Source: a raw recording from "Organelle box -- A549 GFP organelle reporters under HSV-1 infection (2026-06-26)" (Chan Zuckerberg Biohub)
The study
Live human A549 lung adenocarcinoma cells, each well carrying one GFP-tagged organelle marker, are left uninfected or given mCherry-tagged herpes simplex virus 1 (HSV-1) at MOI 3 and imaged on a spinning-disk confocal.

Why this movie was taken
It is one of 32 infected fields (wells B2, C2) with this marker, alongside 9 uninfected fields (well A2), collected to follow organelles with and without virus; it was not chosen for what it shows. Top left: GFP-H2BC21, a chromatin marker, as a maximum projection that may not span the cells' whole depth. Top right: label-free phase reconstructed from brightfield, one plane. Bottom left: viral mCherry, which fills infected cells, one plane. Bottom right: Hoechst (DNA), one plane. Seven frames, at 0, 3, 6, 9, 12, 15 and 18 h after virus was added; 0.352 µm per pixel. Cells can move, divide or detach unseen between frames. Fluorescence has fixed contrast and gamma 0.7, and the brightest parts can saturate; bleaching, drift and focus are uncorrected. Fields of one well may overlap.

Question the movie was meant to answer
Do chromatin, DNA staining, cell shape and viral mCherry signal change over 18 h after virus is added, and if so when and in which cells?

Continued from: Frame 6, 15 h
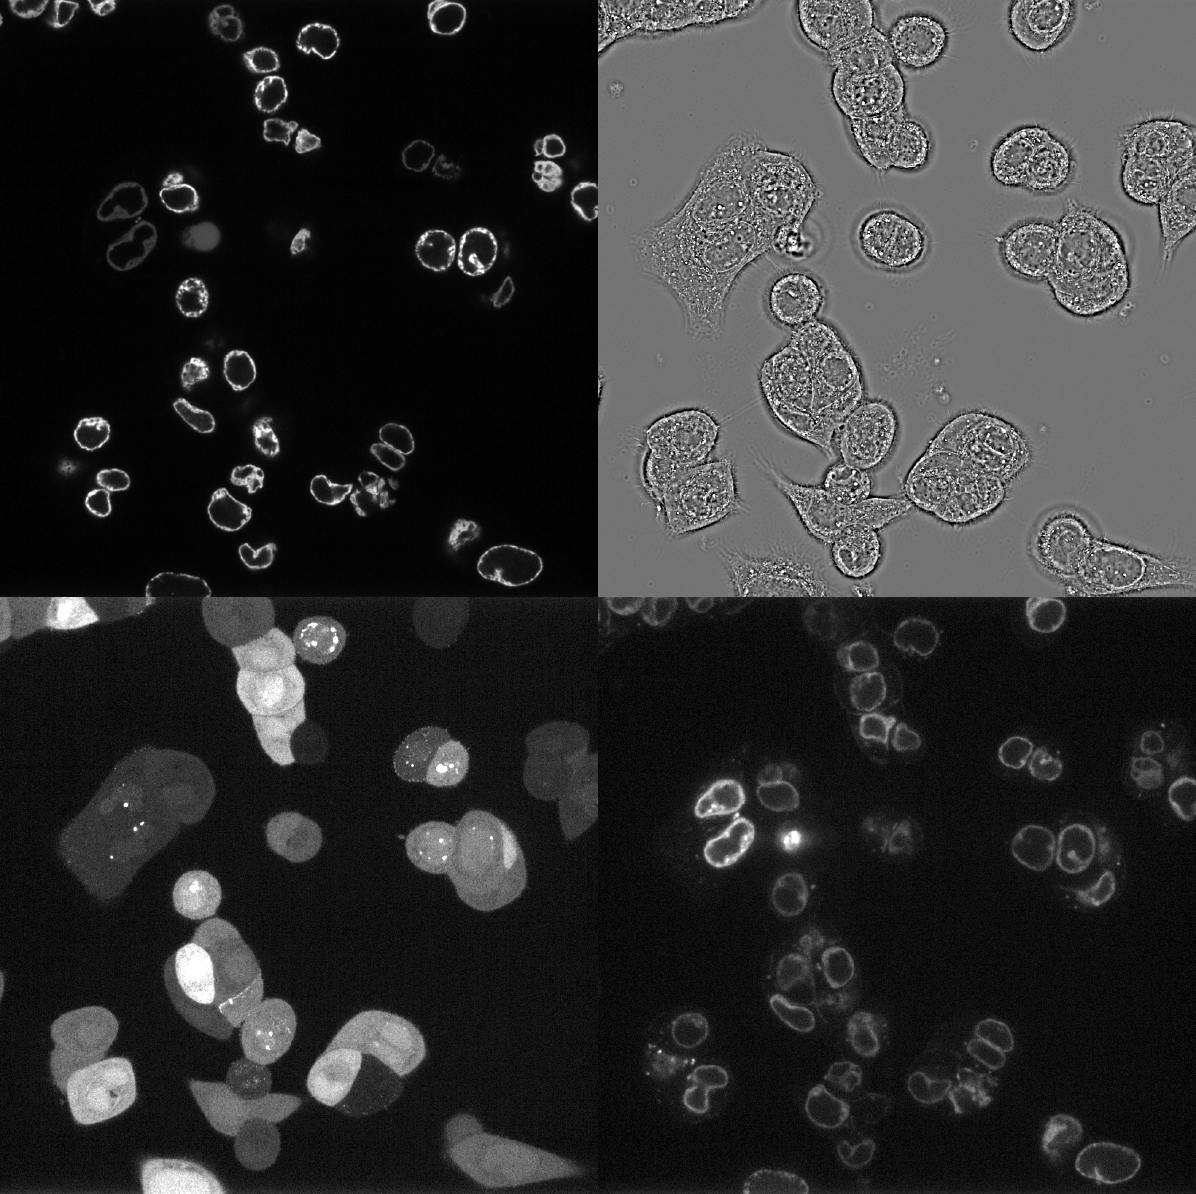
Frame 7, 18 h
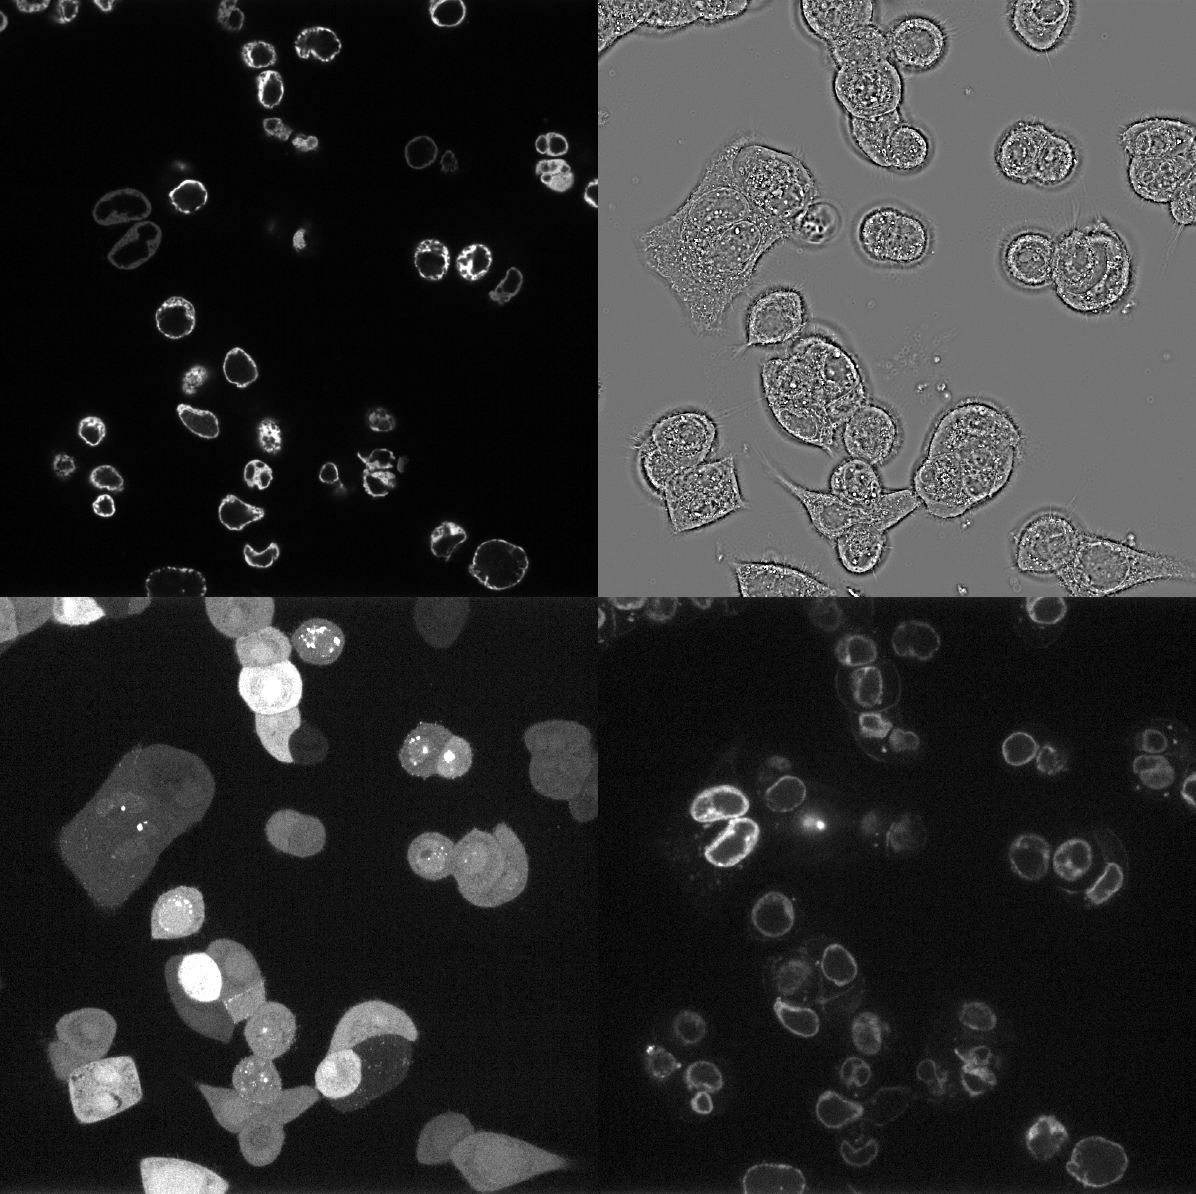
Late infection is now mainly rearranging viral protein and chromatin in cells that mostly remain intact and attached, with no wave of lysis. In the isolated cell below the large syncytium-like one, a patchily filled nucleus has enlarged and hollowed into a GFP-H2B ring, while mCherry puncta have spread from one cluster to an arc around it. The cell has also spread slightly. Elsewhere some nuclei have shrunk, with coarser rims, as in the right-hand pair, which lost about a quarter of its nuclear area, perhaps reflecting late nuclear damage.

The large cell keeps similar mCherry across its three nuclei with no sharp step, which favours fusion, although a curved phase contour still borders the former compact cell. In the right-hand island a sharply brighter sliver has vanished: mCherry there fell by about half, to its neighbours' level. That fits cytoplasmic mixing, or the bright cell slipping out of the imaged plane. Three touching lower cells have also converged in mCherry, but retain outlines, so fusion there is unproven. Sharp steps persist in the lower-right island, where cells have reshaped without mixing. The beaded junctional line has faded, arguing against steady accumulation there.

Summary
HSV-1 infection converts A549 nuclei from mottled, chromatin-filled spaces into hollow compartments rimmed by host chromatin, probably because viral replication compartments grow inside them. At 0 h no cell showed mCherry. By 3 h about four cells expressed it faintly, three of them with partly cleared nuclei. By 6 h roughly half the field was infected, with GFP-H2B and Hoechst pushed into matching rims in advanced cells and the first mCherry puncta over nuclei. By 9 h infection had reached most cells, and puncta were brighter and more widespread. A large binucleate cell began clearing at 12 h and was thin-rimmed by 15 h, when it probably fused with a compact neighbour; one rounded cell was later still, filled at 12 h and hollow at 15 h. At 18 h nearly all nuclei had rims or coarse clumps, and some had shrunk. Many cells rounded between 3 and 6 h, but several later respread. Most stayed attached, so the visible late outcome was remodelling rather than mass lysis.

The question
This movie answers it largely. All four features change. Viral mCherry rises from background at 0 h to a few cells at 3 h, about half by 6 h and most by 9 h, with levels differing widely between neighbours at 18 h. GFP-H2B and Hoechst move together into rims, starting in three cells at 3 h, in many by 6–9 h, and in the last ones only at 12–15 h. In two uninfected fields, mCherry stays at background, nuclei stay filled and cells keep spreading and dividing, so hollowing can be assigned to infection with confidence. Rounding and contraction begin by 3 h, when uninfected cells do not contract, so virus or inoculum is the likely cause; they are partly reversible. Hoechst also dims in the uninfected fields, so overall dimming cannot be read as DNA loss.

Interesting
1. Neighbours may fuse, both early and late. At 3 h mCherry filled a cell with a hollow nucleus but stopped short of the mottled nucleus beside it; at 6 h one envelope spanned both, and the second nucleus hollowed by 9 h. The large binucleate cell's mCherry equalised with its compact neighbour's by 15 h and stayed similar at 18 h. Confidence is moderate for the late case, where a phase contour persists, and lower for the early one, since overlap could mimic it. Test: mix cells carrying two cytosolic colours, photobleach across the contour, and compare with a fusion-defective gB mutant.

2. Two cells without clear mCherry acquired clumped chromatin at 9 h, then held several small or fragmented nuclear bodies in intact cytoplasm, and mCherry rose in both. Attempted division colliding with infection is more likely than apoptosis, with moderate confidence; a link to virus is unproven. Test: minute-scale imaging with a spindle marker and a caspase reporter.

3. mCherry puncta became fewer and brighter over the large cell's nuclei, but spread into an arc in the isolated cell below it. They could be assembly sites or reporter aggregates. Confidence in the pattern is fair, in its meaning low, given one plane. Test: z-stacks, capsid staining and correlative electron microscopy.

